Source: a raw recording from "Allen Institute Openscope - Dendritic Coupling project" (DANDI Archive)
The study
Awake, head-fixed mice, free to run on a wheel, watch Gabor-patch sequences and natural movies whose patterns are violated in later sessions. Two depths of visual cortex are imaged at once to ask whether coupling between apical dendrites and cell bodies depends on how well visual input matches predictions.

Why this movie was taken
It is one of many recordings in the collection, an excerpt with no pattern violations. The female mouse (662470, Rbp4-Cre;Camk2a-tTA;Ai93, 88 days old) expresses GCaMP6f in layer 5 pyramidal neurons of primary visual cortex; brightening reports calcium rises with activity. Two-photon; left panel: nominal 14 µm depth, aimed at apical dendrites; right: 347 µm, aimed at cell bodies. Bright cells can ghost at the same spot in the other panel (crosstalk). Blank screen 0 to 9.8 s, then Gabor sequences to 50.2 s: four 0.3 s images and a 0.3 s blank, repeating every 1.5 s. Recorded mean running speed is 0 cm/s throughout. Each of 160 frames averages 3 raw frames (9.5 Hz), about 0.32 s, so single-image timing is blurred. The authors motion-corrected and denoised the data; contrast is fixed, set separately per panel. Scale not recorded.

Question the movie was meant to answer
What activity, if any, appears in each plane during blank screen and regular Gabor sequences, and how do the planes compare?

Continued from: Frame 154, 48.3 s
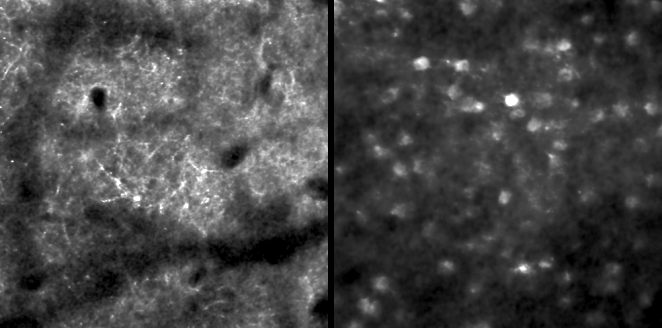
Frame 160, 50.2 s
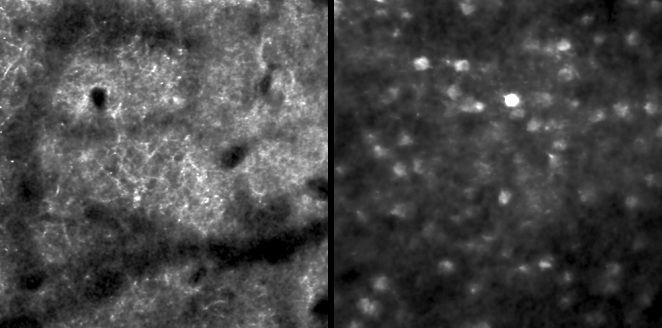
The paired tuft and soma event ends quickly, and layer 5 then returns to brief bursts in separate neurons. The central tuft segments and the lower-edge soma both drop sharply by 48.6 s, with the soma nearer baseline by 48.9 s. This matched rise and fall strengthens the case for coupling, though shared input remains possible.

A wedge-shaped soma brightens from 48.6 s and peaks at 48.9 s together with a star-shaped cell toward the lateral edge; both are fading by 49.2 s. The first begins before the nominal 48.8 s restart, so that restart is an unlikely trigger. The lower-edge soma's immediate neighbour flares alone at 49.5 s, and the tufts that accompanied the earlier cell do not reappear. The central soma's bright area grows at 49.9 to 50.2 s, probably from renewed firing, and its matching tuft-plane spot returns as likely crosstalk. As the Gabors end, layer 5 activity remains sparse and asynchronous, with only occasional tuft partners.

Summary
Layer 5 pyramidal neurons link two input zones: a deep soma with basal dendrites, and a tuft near the surface. Spikes and dendritic events in either compartment let calcium in, which GCaMP6f reports. In this still mouse, somata fired sparsely and mostly in turn. During the blank screen, single cells flared at 0.3, 3.8, 5.0, 6.0, 7.6 and 9.5 s. After Gabor onset at 9.8 s two somata fired together at 10.1 to 10.4 s, but no population response followed, and bursts continued in scattered cells (11.7, 16.4, 18.9, 21.1, 22.1, 24.6, 27.5, 28.4, 32.8 s). Tufts mostly showed small, brief local signals.

From about 37 s, larger events appeared. Star-shaped tuft branches lit up near 38 s and at 39.4 to 40.1 s, when other branch sets joined. A central soma burst at 37.2 to 37.6 s, then held high calcium from 39.8 s, with partial decay and regrowth to 50.2 s. Central tuft segments and a lower-edge soma rose together at 43.6 and 48.0 to 48.3 s, fading within about a second.

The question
The movie answers this partly. Both planes are active in both periods, and local brightenings in the deep plane are about as frequent during the blank (0.9 per second) as in the first 27 s of Gabors (1.1 per second). The deep plane shows discrete somatic bursts. The tuft plane shows points and short segments, with branch-wide events only later (36.9 to 37.2, 37.9, 39.8, 42.6, 43.6, 48.0 to 48.3 s). No response securely locks to sequence onset or the 1.5 s cycle: the diffuse signal varies at that period by under 1%, no more than at some other slow periods, though averaging could hide brief responses. Most somatic flares lack a visible tuft partner, as at 27.5 and 49.5 s. In other V1 work, nearly all tuft events appeared in the soma but about 40% of somatic events faded before the tuft (PMC6974354), so unmatched bursts are expected even in coupled cells. Branches cannot be traced to somata, and the spot over the saturated soma is probably crosstalk.

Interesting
1. Some somata repeatedly pair with particular tuft sites. The lower-edge soma and central segments rose and fell together at 43.6 and 48.3 s, but at 10.1 to 10.4 s only one segment joined. A lower-corner soma matched a thin branch at 40.1 and 42.6 s but not at 7.6 s. They could belong to one cell, or share input, with the tuft joining to varying degrees. Confidence is moderate that the pairings are real, low on their cause. Tracing trunks in a structural stack and correlating the full session against time-shifted controls would test it.

2. One central soma kept calcium high for about ten seconds. Prolonged bursting or slow clearance in a high-expressing cell could explain it. I am confident in the elevation, unsure of the mechanism because of clipping. Unclipped traces and targeted electrical recording would separate these.

3. Activity is richer after about 37 s, although running stays at zero: deep-plane brightenings come about three times as often, and up to 2% of the tuft plane is active at once, against 0.3% before. The diffuse signal of both planes dips to a low at 33.8 s and recovers just before. A change in arousal could raise tuft and somatic excitability; a depth shift could explain the dip, but less easily the surge, since overall brightness then resembles the start. Confidence is moderate in the increase, low in its cause. Event counts across the session, aligned to pupil size and checked against focus, would test it.

